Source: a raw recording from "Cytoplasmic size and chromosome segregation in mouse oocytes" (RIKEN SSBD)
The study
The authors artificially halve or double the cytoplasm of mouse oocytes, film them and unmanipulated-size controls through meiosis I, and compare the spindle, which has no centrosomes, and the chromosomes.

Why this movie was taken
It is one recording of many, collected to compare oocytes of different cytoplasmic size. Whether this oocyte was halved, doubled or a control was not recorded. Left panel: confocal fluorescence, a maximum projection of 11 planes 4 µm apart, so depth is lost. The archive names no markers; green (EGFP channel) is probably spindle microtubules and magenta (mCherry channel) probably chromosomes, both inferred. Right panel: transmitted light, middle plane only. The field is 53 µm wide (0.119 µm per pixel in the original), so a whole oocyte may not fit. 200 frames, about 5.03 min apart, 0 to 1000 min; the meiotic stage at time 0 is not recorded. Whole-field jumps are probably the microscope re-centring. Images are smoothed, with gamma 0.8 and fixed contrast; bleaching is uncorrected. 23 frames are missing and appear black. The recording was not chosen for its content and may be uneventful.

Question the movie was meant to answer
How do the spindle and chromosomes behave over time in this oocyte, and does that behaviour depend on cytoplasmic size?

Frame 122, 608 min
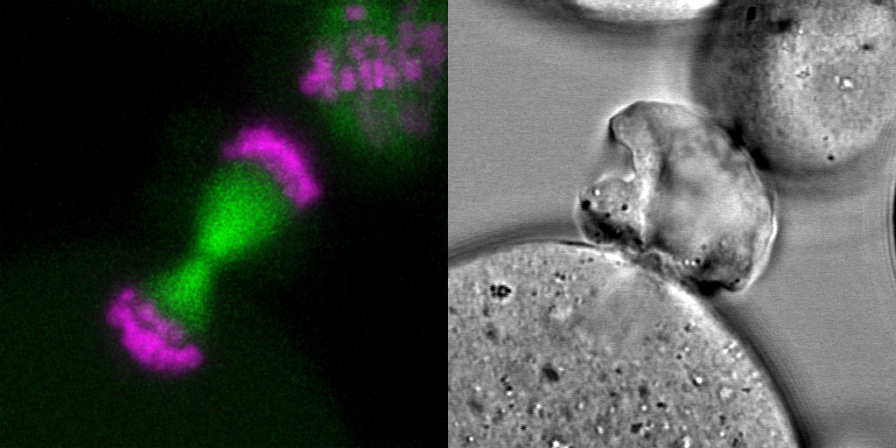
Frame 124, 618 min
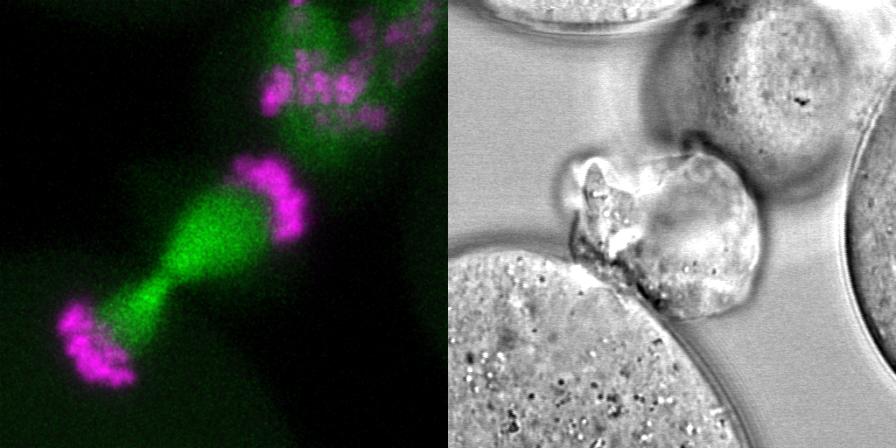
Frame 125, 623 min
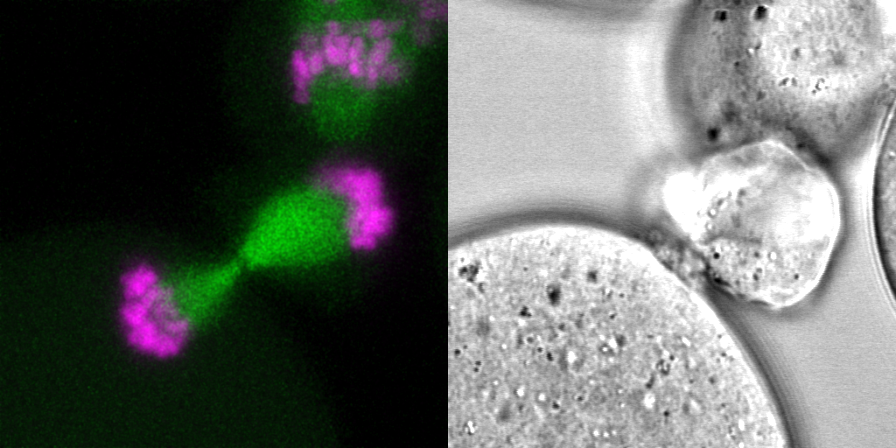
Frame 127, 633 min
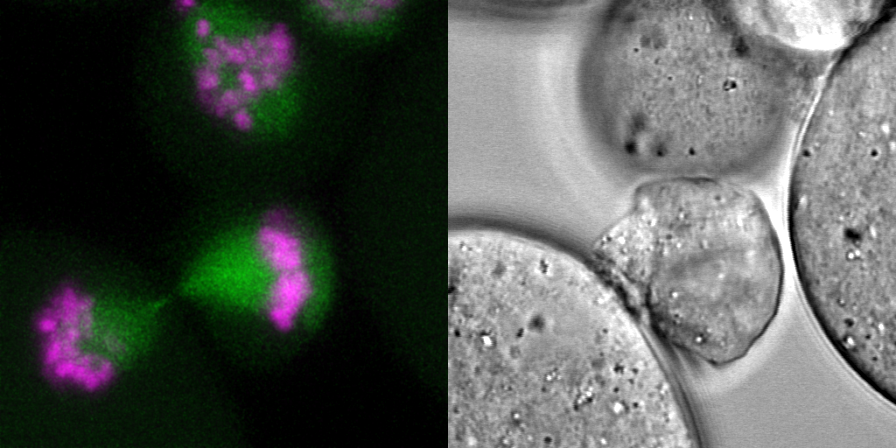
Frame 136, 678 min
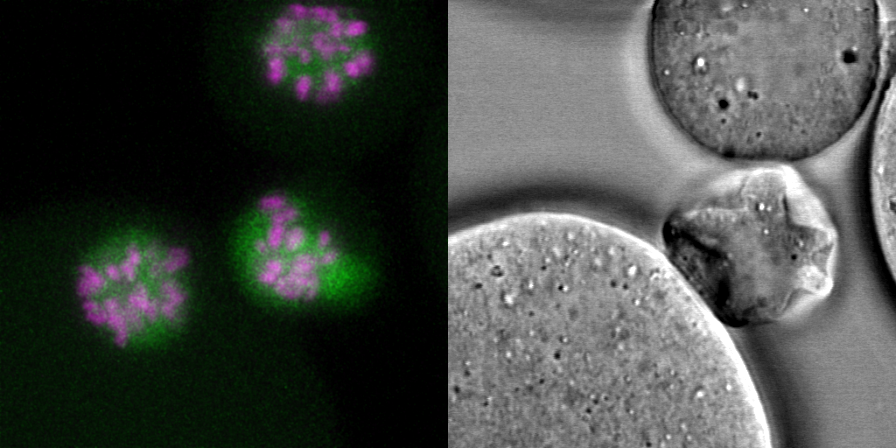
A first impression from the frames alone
Meiosis II-like spindles of nearly equal size in two cells of very different volume. Seen: the polar body is about 24–27 µm wide and its spindle about 18–20 µm long with a band about 14 µm long. The neighbouring oocyte, from a partial arc about 64 µm wide, has a spindle about 16–18 µm long and a 14 µm plate. If both cells are spheres, volume differs more than tenfold while spindle length barely differs. Inference: spindle length here does not follow cell volume simply. Chromatin-driven assembly or an inherited surplus of spindle material could set it. This small-cell comparison bears on the study's size question, although the two cells come from different oocytes and one is a polar body.

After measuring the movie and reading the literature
Tiny polar body builds an oocyte-sized spindle
In one case, a small cell cast off by a mouse oocyte built a two-ended spindle about 19 µm long, slightly longer than the roughly 18 µm spindle of a neighbouring oocyte with about ten times its estimated volume.

Tests that could not be run come first. The claim needs 3D pole-to-pole length, whole-cell volume and true sister pairs. Depth was projected away, the oocyte is cut by the field edge, and the polar body's sister is out of view, so none was possible. The comparison is 1 polar body with 1 unrelated oocyte.

What is seen. A mouse oocyte ending meiosis I discards half its chromosomes in a polar body. Here one such cell, cut from the right-hand oocyte with a midbody, has a two-ended spindle from about frame 145 to 200. Its spindle measures 19.1 µm against 17.5 in the neighbouring oocyte; widths (12.7, 12.1) and plates (11.5 each) are alike. Axial profiles with one common threshold agree: the polar body is longer in 30-32 of 32 frames. The polar body is about 26.5 µm wide, the oocyte mostly 54-65 by short arcs: about tenfold in volume, loosely.

Could the projection make this? It can shorten a tilted spindle and could account for the 1-2 µm difference, which itself shrinks to 1 µm by the end. So 'nearly equal' is safe, 'longer' is not. In the most edge-on frames the lengths remain 19.6 and 17.7 µm. Smoothing, gamma and thresholds shift absolute length but not the comparison.

Why is untested. Chromosomes alone can induce spindles in mouse eggs (PMC3179692). Inherited material is another candidate: while still joined, this polar body held 78-85% of midzone EGFP, and the polar body had the larger share in 4 of 4 divisions. But only 1 of those 4 is shown to hold a lasting bipolar spindle; in 2013_12_19_L10 the polar body formed a crescent and ring instead. Inheritance is therefore not enough. The bipolar cell is also unusually big for a polar body (its neighbour's is about 18 µm), and an off-plate chromosome may stretch its spindle.

Oocyte spindles vary too: 17-22 µm in the meiosis II-like stage. I first took this as size scaling; the diameter fits do not support that, and I withdraw it.

Nearest known result: in two-cell mouse blastomeres, tripling volume lengthens the mitotic spindle by only about a sixth, and chromosome number does not set length (PMC4757572). That makes the present case less surprising and counts against chromatin amount as sole ruler. The source abstract does not mention polar bodies; the paper could not be opened. What is left as new is a single small-cell example, not a rule.

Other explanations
1. Oocyte spindle tilted and really much longer. Edge-on frames still give 17.7 vs 19.6 µm; maximum 19.5. Residual tilt of 1-3 µm is possible and could erase or reverse the small difference, but not create near-equality from a large one. About 10%.
2. This oocyte has an unusually short spindle. Partly supported: 21.9 µm in 2013_12_19_L10; 20.4 and 17.0-17.3 in L21, one of these of unverified stage. The polar body is 13% shorter than the longest. About 15-20%.
3. Spindle length is only weakly dependent on volume anyway. Blastomere data (34.7 to 40.7 µm for threefold volume) imply an exponent near 0.15, so about 12-13 µm for this polar body; extrapolated to another cell type, so a guide only. Reduces the surprise.
4. Stretching by an off-plate chromosome or abnormal cycling: longest (21 µm) around frames 159-160, then the gap shrinks. Likely a contributor.
5. Unusually large polar body (26.5 µm; the neighbour's is about 18 µm). Likely; limits generality.
6. Threshold artefact: rejected.

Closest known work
Nearest opened: PMC4757572, two-cell mouse blastomeres in mitosis. Tripling volume lengthens the spindle from 34.7 to 40.7 µm; doubling gives no significant change; a lower nuclear-to-cytoplasmic ratio gives longer spindles; chromosome number sets width but not length. Same: weak volume dependence. Differs: mitosis and enlarged cells; its finding that chromosome number does not set length counts against chromatin amount as the ruler here. Left as new: one small-cell meiotic example, a polar body.
PMC3179692 (opened): chromosomes or DNA beads induce spindles in mouse eggs; no length scaling in passages read.
PMC7253481 (opened in part): MII cytoplasm supports kinetochore-independent bipolarization; no polar-body measurement in passages read.
PMC10889803 (opened in part): review of cell size and segregation, describes the source paper.
PMC12800424 (opened in part): altered DNA-to-cytoplasm ratio causes spindle defects in mouse embryos.
Spindles in mouse first polar bodies are long known from memory; not verified (34 found no direct paper).

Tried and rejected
WITHDRAWN from the first version: that spindle length is greater in larger oocytes. The diameter fits do not establish it: the two zona-enclosed oocytes have MI spindles of 26.2 and 26.4 µm vs 22.1 and 21.3 in the two zona-free ones, but fits of 56-70 and 57-66 µm overlap 56-61 and 56-63. The zona, date and unknown treatment are confounded with size. The exponent and 7-11 µm prediction based on them are also withdrawn.
First segmentation clipped the poles and was replaced. Gradient-ray circle fits of oocytes were unstable and not used.
Sister-pair test, needed but not achieved: the neighbour and its own polar body have green bodies of 15-16 and 15-18 µm at frames 131-139, but neither is clearly bipolar and the green nearly fills that crumpled cell. The bipolar polar body's true sister is out of field later.
The midbody-share measurement failed at main frames 89-91 and at 2013_12_19_L10 frames 109-110 (neck or chromosome sets misassigned, or in one frame a bare 38% on the oocyte side, which agrees); those are not counted.
The last search was refused for quota.

